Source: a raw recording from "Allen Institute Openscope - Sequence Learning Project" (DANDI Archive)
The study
Head-fixed mice on a running wheel passively watch three 2 s natural movie clips (A, B, C), in random order or as a trained A-B-C sequence, while two-photon microscopy images several visual cortical areas. It asks whether cortical neurons come to predict a learned sequence.

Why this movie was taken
It is one of many routine recordings, not chosen for what it shows, from a random-order session with no earlier training on record. Awake female mouse, 126 days, Cux2-CreERT2;Camk2a-tTA;Ai93: GCaMP6f in upper-layer excitatory neurons brightens when a cell fires. Posteromedial visual cortex (PM), 280 µm deep, one plane. Left: fluorescence, fixed contrast. Right: dF/F against each pixel's median in this clip, black 0% to white +103%; flickering speckle is noise. 142 frames, about 0.42 s apart, each averaging 4 raw frames, so brief events are blurred; 59.32 s, from 12 min into the session. Pixels 1.2 µm. Motion-corrected by the authors, cropped, shrunk and smoothed. Clips or grey screen change every 2 s (grey at 0.7, 8.8, 18.8, 20.8, 42.8, 46.8, 56.8 s). Recorded running speed is 0 until about 18 s, then mostly 4-20 cm/s.

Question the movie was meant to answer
Which cells in this field change brightness, when, and is there any relation to the clips, grey screen or running?

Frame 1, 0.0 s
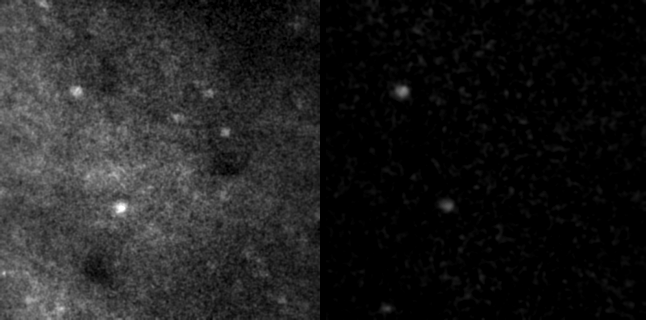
This is a thin optical slice through the upper layers of posteromedial visual cortex (PM), a higher visual area, in an awake mouse. The excitatory neurons here receive input from primary visual cortex and other areas, and signal by action potentials. Each spike opens voltage-gated calcium channels; calcium binds GCaMP6f and fluorescence rises quickly, then decays over hundreds of milliseconds, so a bright cell reports recent firing rather than single spikes. Between the cell bodies, the diffuse glow is probably neuropil, the mesh of labelled dendrites and axons, and the dark patches are probably blood vessels, which lack the indicator.

The recording asks whether these neurons follow the natural clips, the grey screen or the animal's running. With random clip order and no earlier training on record, it can serve as a baseline for learned prediction.

The mouse is now still, and a clip should be ending, with grey due at 0.7 s. Firing is sparse: two well-separated somata stand clearly above their own medians, and a fainter spot near the lower edge may be a third. Several other bright spots show no matching dF/F, so their brightness is near their usual level, perhaps from strong indicator expression or steady activity. One frame cannot link the active cells to the clip.

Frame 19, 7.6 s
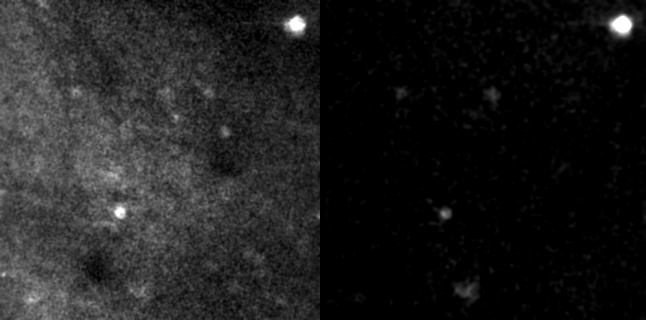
One neuron near the corner beyond the large vessel-like patch has begun firing strongly, almost certainly a burst or sustained train. It is silent at 5.0 s, climbs from 5.5 s and passes the dF/F display limit by 6.7 s. Calcium is probably entering faster than the cell can clear it, so GCaMP6f signal accumulates. The rise began during one clip and outlasted the change due near 6.8 s, so it does not neatly follow one clip; the mouse is still, so running cannot explain it.

Other neurons fire briefly and separately. The upper-left cell falls quiet by 1.3 s and is weakly active again at 7.6 s. A cell at the field's edge peaks at 0.8 s, just as grey replaces the clip, and two others are active at 2.1-2.5 s, well into grey, so activity does not require a clip. The brightest lower soma rises again at 5.0 s; its 7.6 s signal sits a few micrometres away while the field as a whole stays aligned, so an overlapping second neuron or a small axial shift is likelier than sideways movement. The neuropil stays fairly steady, consistent with sparse, unsynchronised firing.

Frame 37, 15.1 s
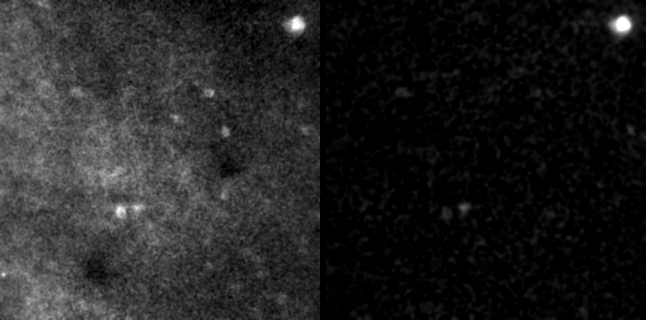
The corner neuron neither stays on nor switches off cleanly: its firing probably slackens, then resumes. Its fluorescence already eases after about 9.7 s, in grey, although dF/F stays near the display limit through 11.4 s; it is clearly dimmer from 12.6 to 13.9 s, then recovers by 15.1 s. GCaMP6f normally decays within hundreds of milliseconds, so seconds of elevated signal imply continuing spikes rather than slow decay from one burst. The recovery falls around the change due at 14.8 s, but the earlier signal spanned clip and grey, so this gives little evidence of clip driving.

Other neurons take turns. The brightest lower soma stays active to 8.4 s and then fades in place, favouring real firing over tissue motion. A close neighbour is active at 10.1 s, and another from 13.0 to 15.1 s, suggesting that adjacent cells are not locked together. A bottom-edge cell is active at 12.6 s, and the upper-left cell flares at 13.5 s, about 0.7 s into a clip, and mostly fades by 15.1 s. The mouse is still throughout, so running is not required.

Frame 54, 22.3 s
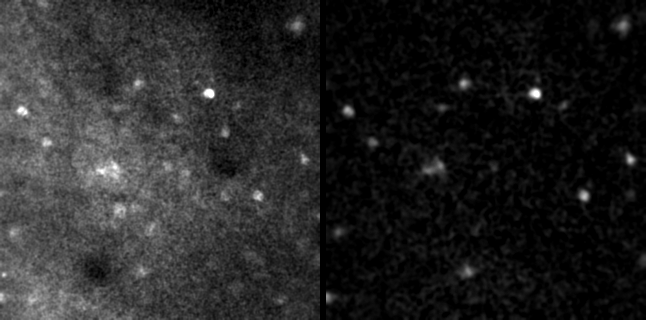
More neurons have been recruited, and the active set has largely changed. Roughly ten scattered cells stand above their medians at 22.3 s, far more than in any earlier sampled frame. The screen should have been grey since 18.8 s, so no clip is driving them at that moment, while the mouse has been running since about 18 s. Locomotion and arousal can raise excitability in mouse visual cortex, which is a plausible cause, although in PM running often goes with lower activity while stimuli are shown (PMC8967903). Only a couple of cells are active at 19.8 s and recruitment builds from about 21 s, as running speeds up, so it lags running onset; prolonged grey or axial tissue movement could also contribute.

The corner neuron goes the other way: it peaks around 16.0 s, declines smoothly from 16.8 s and is faint by 22.3 s, probably as its spiking tapers. The brightest lower soma is active from 16.4 to 18.5 s, then drops. Two right-edge cells fire from about 17.2 s, early in a clip and around or before running onset. A central cell flares by 19.4 s, about 0.6 s after grey begins, and is weak by 21.0 s, so running does not switch every neuron on together.

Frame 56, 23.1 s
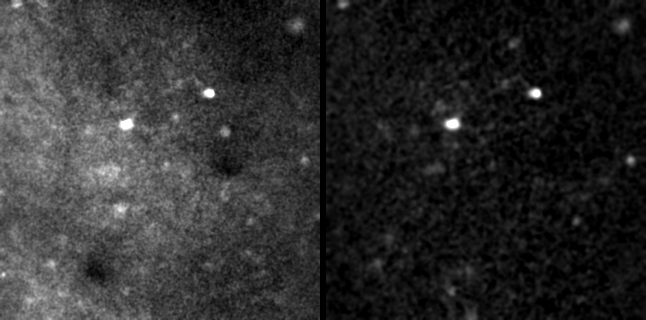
The neurons that were active together in grey have mostly fallen silent, and one different neuron has fired an abrupt, strong burst. Most of the scattered group is already dimmer at 22.7 s and nearly gone by 23.1 s, which fits GCaMP6f decay after brief firing. Each frame averages about 0.4 s and clip A is due at 22.8 s, so the start of this decline cannot be placed before or after the clip. Recorded running continues, so locomotion alone does not hold these cells active.

The new cell, left of centre, shows nothing clear at 22.7 s and exceeds the dF/F limit at 23.1 s. Such a fast rise suggests several closely spaced spikes. It matches the onset of clip A after about 4 s of grey, making this the best candidate so far for a visual response, but one event could be coincidence. The neuropil also brightens clearly and broadly, as it did less strongly when a clip replaced grey at 2.8 s with the mouse still, so visually driven input is a likely cause, though axial motion during running could contribute.

The strongest upper cell stays bright across grey and clip, so it probably keeps firing independently of the transition.

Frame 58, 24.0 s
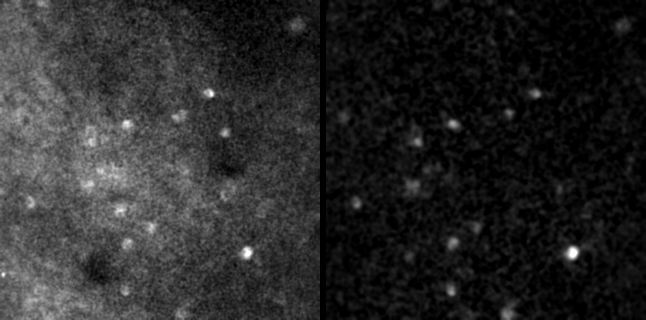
Activity is passing from one set of neurons to another within a single clip, A. The left-of-centre cell that burst near clip onset is still strong at 23.6 s but much dimmer by 24.0 s, as expected if its spiking was brief and calcium is now being cleared. The strongest upper cell fades over the same interval, so its firing also appears to slacken. Meanwhile a lower-right neuron goes from nothing clear at 23.1 s to faint at 23.6 s and near the dF/F limit at 24.0 s, roughly 1.2 s into the clip, suggesting a late burst.

Several weaker cells, mostly left and below, join from 23.6 s. In visual cortex, natural movies commonly drive different neurons at different moments as features cross their receptive fields. This staggered order fits that, but needs repeats of the same clip. The neuropil glow is strongest at 23.1-23.6 s and is subsiding, though still raised, at 24.0 s, as a transient response to the clip replacing grey would do; axial motion during running could contribute to it and to the weaker cells.

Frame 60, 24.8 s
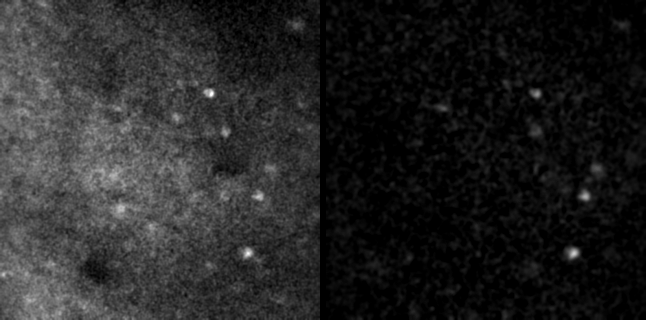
Most of the weakly active neurons fall silent together as the clip ends, leaving only a few cells firing. The scattered left and lower cells have already dimmed by 24.4 s and are almost gone by 24.8 s, a loss fast enough for GCaMP6f decay after brief spiking. Because so many weaken together, axial motion during running may also contribute.

The lower-right neuron behaves differently: it stays at or near the dF/F limit through 24.4 s and then declines, so it probably kept spiking late into the clip. The strongest upper cell weakens at 24.4 s but recovers by 24.8 s, suggesting renewed firing rather than one long decay.

Two neighbours above the lower-right neuron become active by 24.8 s, one clearly and one faintly. This is about when the next clip is due, but frame averaging cannot separate a late response to the old clip from an onset response to the new one. Unlike at 23.1 s, this change brings no obvious neuropil brightening.

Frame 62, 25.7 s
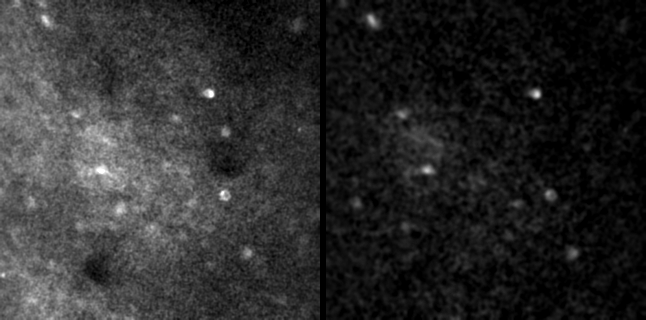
A new set of neurons takes over as clip C begins, again in staggered order. The upper-left corner cell and the strongest upper cell rise together by 25.2 s, about 0.4 s after the expected clip change, and the upper cell exceeds the dF/F limit. Because that cell also fired through grey and the previous clip, its surge looks more like fluctuating ongoing activity than a clean onset response. A left neuron, different from the one that burst at 23.1 s and already intermittently active since 22.3 s, is faint at 25.2 s and clearly brighter at 25.7 s, so its spiking probably builds later.

The lower-right neuron keeps fading gradually, while its clearest neighbour is gone by 25.2 s, suggesting spiking has stopped.

At 25.7 s another cell shows a ring, as expected when GCaMP6f fills cytoplasm but is largely excluded from the nucleus. A faint, streaked glow among the left cells could be active dendrites or axons, and the neuropil as a whole brightens again, about 0.9 s into the clip. However, the nearby vessel-like dark patch also changes shape, so axial motion during running may have brought some of this into focus.

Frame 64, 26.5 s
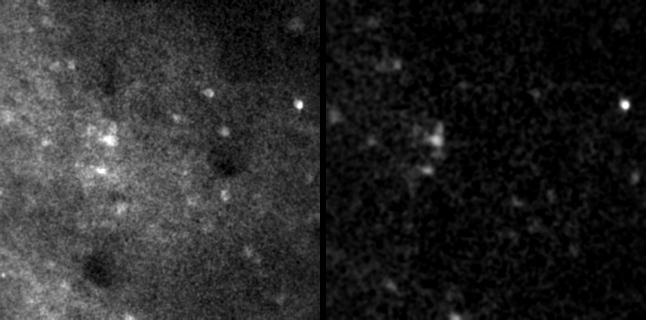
Firing passes to another small group late in clip C, while cells that were active near its start fall silent. The strongest upper cell and the upper-left corner cell fade sharply by 26.1 s and are close to their medians by 26.5 s. This fits GCaMP6f decay once spiking stops, and the lower-right neuron finishes its slower decline.

Where there was only a streaked glow at 25.7 s, a branched patch flares by 26.1 s, about 1.3 s into the clip, and then partly fades. It is wider than a single soma and has distinct lobes, so it may be a few adjacent cells, or a firing neuron with calcium in its proximal dendrites. A neighbour or process beside the left cell below it lights up only at 26.1 s. Axial motion during running could contribute, but distant cells do not brighten together.

The clearest new burst is a right-edge neuron, absent at 26.1 s and beyond the dF/F limit by 26.5 s, as a far-left cell begins to rise. That is about 1.7 s into the clip, so clip onset or running onset is an unlikely trigger; a late feature of clip C or spontaneous firing remains possible.

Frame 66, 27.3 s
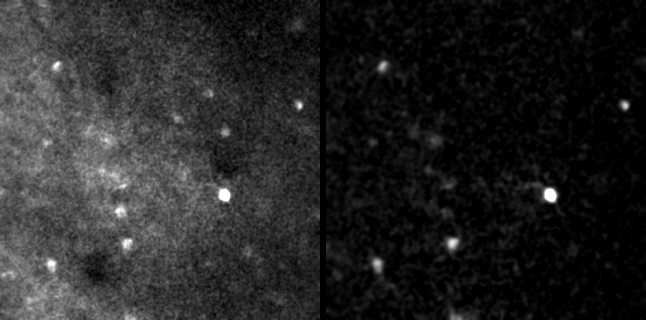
A new group of neurons takes over around the change from clip C to clip B due at 26.8 s, led by one very strong burst. The neuron just below the right-hand vessel-like patch, weakly active on and off since 25.7 s, is far beyond the dF/F limit by 27.3 s, so calcium is probably building through a rapid spike train. A thin process beside it also brightens, probably a dendrite filled with calcium as spikes spread back into it. Its soma was already visible at rest, so axial motion alone is unlikely to explain the surge.

Two lower-left neurons are faint at 26.9 s and clear by 27.3 s. An upper-left cell instead rises by 26.9 s and then holds or dims slightly. These are compatible with visual onset responses at different delays, but need repeats of the clip. A far-left cell, by contrast, was rising by 26.5 s, peaks at 26.9 s and fades by 27.3 s, so its firing belongs to the end of clip C rather than the start of B.

The right-edge neuron and the branched patch both fade, suggesting less spiking. Running continues, so it cannot alone explain the turnover.

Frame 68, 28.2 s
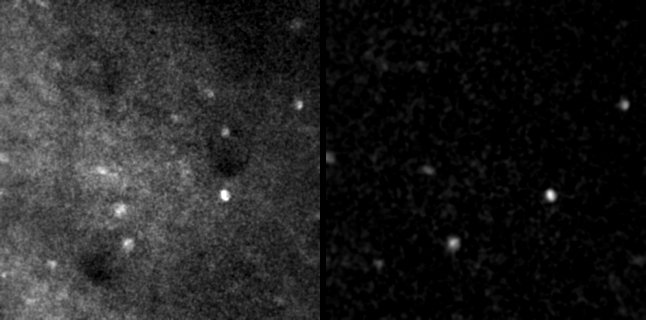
The group that fired around the clip change is now mostly going quiet, at different rates, while the clip should still be running. The upper-left and bottom-edge cells are almost gone by 27.8 s, and the far lower-left neuron fades stepwise, which fits brief spiking followed by calcium clearance. The neuron below the vessel-like patch is still very bright but shrinks below its earlier saturated extent by 28.2 s. Its spike train has probably slackened, although display saturation hides the start of the decline. Its thin process is lost by 27.8 s, perhaps because calcium clears faster from thin dendrites than from the soma; a different faint strand below the soma shows in that frame, so a small change of focus is also possible.

The other lower-left neuron dims by 27.8 s and then holds, and the right-edge neuron also stays moderately active, so both probably keep firing sparsely. The left neuron that brightened at 25.7 s is weakly active at 27.8 and 28.2 s, while a left-edge spot joins only at 28.2 s. The vessel-like patch broadens at 28.2 s, so axial motion could contribute to these weaker changes. Overall, an early strong phase followed by decay remains compatible with a clip-onset response, but does not establish one.

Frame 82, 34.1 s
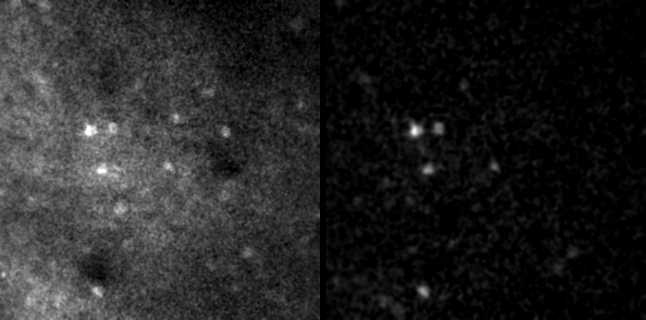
The left-of-centre neuron that burst at 23.1 s bursts again at 31.1 s, about 0.3 s after clip A returns at 30.8 s, and fades by 32.0 s. This time A follows another clip rather than grey, so a response to the start of A itself becomes plausible. The lower-right neuron follows by 32.0 s, about 1.2 s into A as before, which strengthens that reading, although it then stays bright past the change at 32.8 s.

Other firing keeps moving among small groups. The neuron below the vessel-like patch is faint by 29.0 s and near its median by 30.3 s, so its burst has ended. The far-left cell fires at 29.0 s and more strongly at 30.7 s, the end of clip C, as it did near 26.9 s. One lobe of the branched patch lights alone at 29.9 s, about 1.1 s into that C. The right-edge neuron stays active through 31.6 s and then fades, and a left neuron waxes and wanes throughout, suggesting renewed spiking.

By 34.1 s, about 1.3 s into the next C, the same lobe and a neighbouring cell near the dF/F limit stand out with a bottom cell. Running persists, and axial motion may affect the weaker changes.

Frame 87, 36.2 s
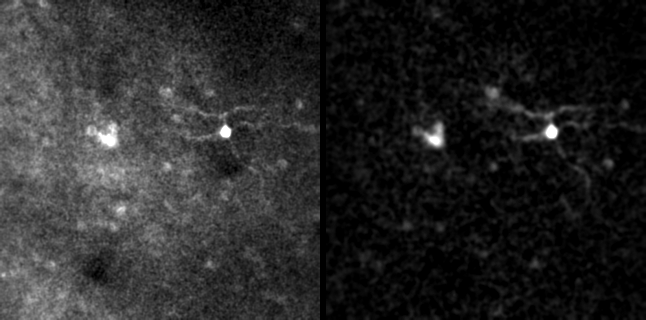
One neuron beside the right-hand vessel-like patch fires so strongly that its dendritic tree becomes visible. Its soma is modestly active at 35.8 s, with some branches already faintly lit, then exceeds the dF/F limit at 36.2 s as thin branches stand out on several sides. Action potentials probably travelled back into the dendrites and opened calcium channels there, although synaptic input could contribute. Soma and branches rise over the same two frames, so the direction of spread is unresolved. Axial motion alone is unlikely, because most other cells do not brighten similarly.

The left neuron kept firing across the change due at 34.8 s, then faded from 35.3 s; its neighbour and the bottom cell had already quietened. Beside it, the branched patch glows weakly at 35.8 s and flares at 36.2 s, as at 26.1 s. Both flares come 1.3-1.4 s into clip C. Its upper lobe also lit alone at that stage of the C clips from 28.8 and 32.8 s, so it is probably a separate neuron, now active in four successive presentations of C. That supports a response timed to a feature of the clip; the four C clips seen at rest evoked nothing there.

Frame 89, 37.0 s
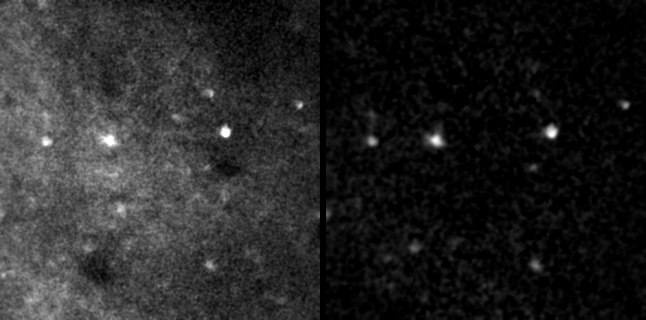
The strongly firing neuron loses its dendritic signal well before its somatic one. By 36.6 s the branches have fallen to roughly a quarter to a half of their peak while the soma stays beyond the dF/F limit, and it only begins to dim by 37.0 s. Thin dendrites have a high surface-to-volume ratio, so pumps clear them faster; a saturated display also hides the first part of the somatic decay. The vessel-like patch beside it narrows, so a small axial shift may have removed some branches from focus.

The left patch loses its side lobes but keeps a compact core, which fits one strongly active soma beside weaker neighbours. A right-edge neuron bursts by 36.6 s and is fading by 37.0 s. It is the cell that burst at 26.5 s, and again it fires 1.7-1.8 s into clip C, about 0.4 s after the patch. A repeated pair in the same order within the same clip strengthens the case for feature-timed responses.

The far-left cell also fires by 36.6 s, before the change due at 36.8 s, as it did near the end of the C clips at 26.9 and 30.7 s. Weaker lower cells brighten by 37.0 s, perhaps as C starts again.

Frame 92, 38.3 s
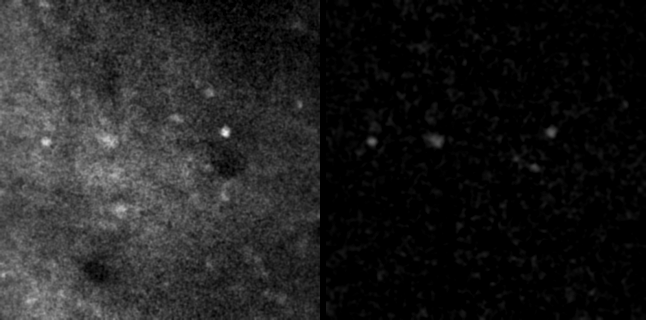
The network quietens midway through the clip, with almost no new firing. The neuron beside the vessel-like patch and the left patch dim stepwise through 38.3 s but stay above their medians. This decay is slow for GCaMP6f after a brief burst, so a few spikes probably continue, or a large calcium load is taking longer to clear. Weaker cells go sooner: the bottom-right cell is nearly lost by 37.4 s, and the right-edge neuron and the lower-left cell by 37.9 s, which fits short spiking around the change due at 36.8 s.

The far-left cell did not simply persist: it weakens by 37.9 s and brightens again at 38.3 s, suggesting renewed firing, again late in clip C.

At 38.3 s, about 1.5 s into this clip, the left patch has not flared again, neither its core nor its upper lobe. This clip is C once more, directly after another C, so the same clip does not drive those cells every time. Adaptation, or calcium and firing left over from the last burst, could explain the failure, but so could spontaneous timing of the earlier flares. Running continues through this lull.

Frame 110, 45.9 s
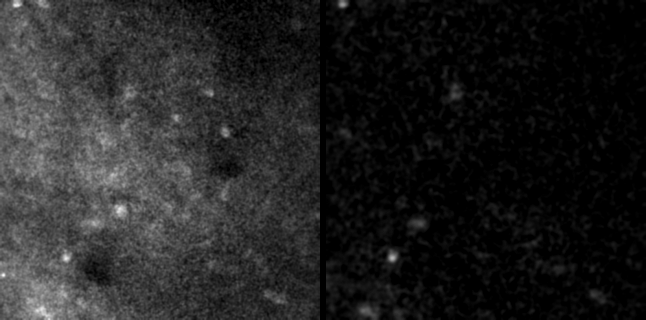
The network keeps handing activity between small groups of neurons during clips, then falls nearly silent in grey. The far-left cell peaks at 38.7 s, at the very end of clip C as before, beside a central-right cell that fires at the same moment. The right-edge neuron that burst at 26.5 and 36.6 s bursts by 39.5 s, only about 0.7 s into clip B, while the left patch has faded. It also fired about 0.9 s into the B clip at 16.8 s, so it may prefer different moments of more than one clip.

By 40.8 s an upper cell, a bottom-left cell and a broader central-left source are active; all three are weaker or gone by 43.3 s, as grey begins. Clip A starts at 40.8 s without a burst in the left-of-centre neuron, so its response to A is not reliable. During grey, the neuropil dims and one neuron near the brightest lower soma dominates, smaller but still active at 44.6 s. This contrasts with the widespread activity in grey at 22.3 s, so grey plus running does not reliably recruit cells.

As clip C begins, the neuropil recovers, and by 1.1 s into it a lower-left neuron, a cell at the extreme upper-left corner and a few weaker cells are active. That fits visual drive, but ongoing fluctuations remain possible.

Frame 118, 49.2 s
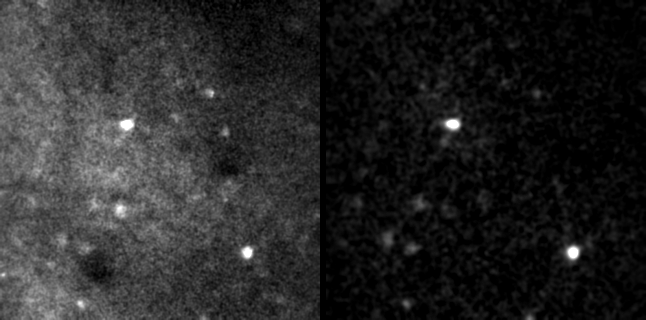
This time the network reorganises in grey rather than falling silent, then fires strongly as the next clip begins. The lower-left neuron peaks late in clip C at 46.3 s, but is nearly gone by 47.1 s. At 46.7 s, about 1.9 s into C, the right-edge and far-left neurons fire together, as both did late in C at 30.7 and 36.6 s; that makes a late feature of C a better explanation for them than the loss of the clip. An upper neuron is also rising at 46.7 s and exceeds the dF/F limit by 47.1 s, so an off-response is possible for it, though it may have started before grey. It then decays, while a bottom-left cell joins at 47.5 s and persists, so firing continues without a clip even as the neuropil dims.

A lower-right neuron is already strong at 48.8 s, too close to the expected onset of clip A to assign, and exceeds the limit at 49.2 s. The left-of-centre neuron goes from nearly nothing to beyond the limit between those frames, with clear neuropil brightening. It is the neuron that burst at the start of A at 23.1 and 31.1 s, so a visual onset response becomes more likely, although axial motion could contribute to the neuropil rise.

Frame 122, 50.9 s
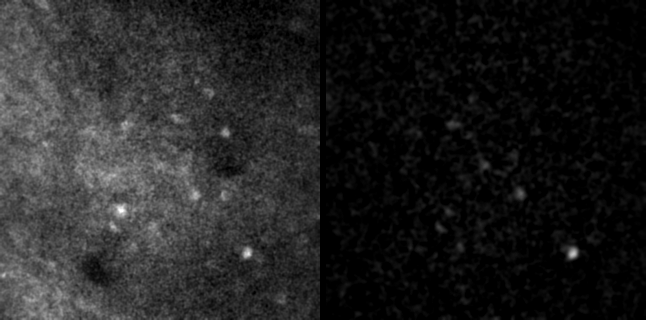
The burst at clip onset breaks up into separate, staggered firing. The left-of-centre neuron stays strong at 49.6 s, then declines stepwise and is nearly at its median by 50.9 s, so its spiking was probably confined to early in the clip and calcium is now being cleared. Its decay broadly resembles that after the 23.1 s burst, which adds modestly to the case for an onset response. The cell just below peaks later, at 49.6 s, and is gone by 50.5 s, so close neighbours again differ in timing.

The lower-right neuron remains very bright through 50.5 s and only then weakens, which implies continuing spikes. Because it was already strong around clip onset, the clip may not have started this firing.

About 1.3 s into the clip, the brightest lower soma brightens, then fades as a small neighbour weakly joins. A central neuron appears at 50.9 s, too close to the change due at 50.8 s to assign to either clip. No shared neuropil rise accompanies it.

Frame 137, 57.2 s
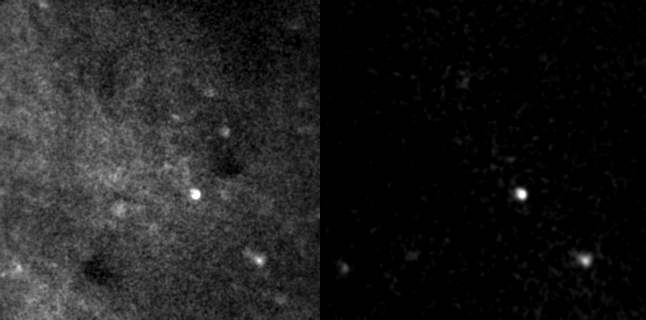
The network keeps passing activity between small sets of neurons, nearly falls silent late in the last clip, then revives in grey. At 51.3 s the left-of-centre neuron rises again, weakly, about 0.5 s after clip A restarts at 50.8 s, its fourth event near the start of A; it stays quiet when A returns at 54.8 s, so the response is selective but unreliable. An upper neuron exceeds the dF/F limit at 52.2 s, mid-clip, then dims by 53.0 s, consistent with a burst and calcium clearance. The central neuron strengthens from 53.0 to 53.9 s, across and beyond the clip change due at 52.8 s, as a left neuron joins, and an upper-left cell bursts briefly at 54.3 s; all are silent or nearly so by 55.1 s.

About 0.4 s after grey is due, the central neuron exceeds the limit again, having shown nothing at 56.4 s. This fits an off-response to losing the clip, but the cell also fired strongly mid-clip, so ongoing activity is equally plausible.

The lower-right neuron quiets by 53.0 s, recovers by 55.1 s and fades. At 57.2 s its close neighbour is the stronger source, so adjacent cells again fire separately. Because neuropil and most somata stay steady, a field-wide focus shift is an unlikely cause of these bursts.

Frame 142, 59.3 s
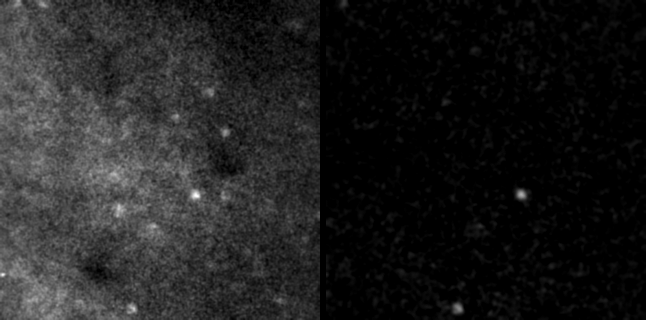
The central neuron keeps firing through grey and slackens around the time clip C begins. It is strongest at 57.6 s, still very bright at 58.9 s, then clearly dimmer at 59.3 s. More than a second of signal near the dF/F limit implies continued spiking, so any off-response to losing the clip would have to be sustained; ongoing activity remains equally plausible. The lower-right pair fades by 58.1 s, and the lower-left-edge cell by 58.5 s, while a weak neighbour above the central cell persists from 57.6 to 58.9 s.

A bottom-edge neuron appears by 59.3 s, about 0.5 s after the change due at 58.8 s, so it could be responding to the clip. The left-of-centre neuron does not burst at this grey-to-C onset. Its four events all came within about 0.5 s of a start of A (22.8, 30.8, 48.8 and weakly 50.8 s), so selectivity for A is plausible, although A at 40.8 and 54.8 s, and twice at rest, evoked nothing.

Across the minute, cells fire sparsely in turn during clips, grey, rest and running. A few are repeatedly timed to one clip, notably several late in C, but six or fewer running repeats of each clip leave this suggestive rather than established.

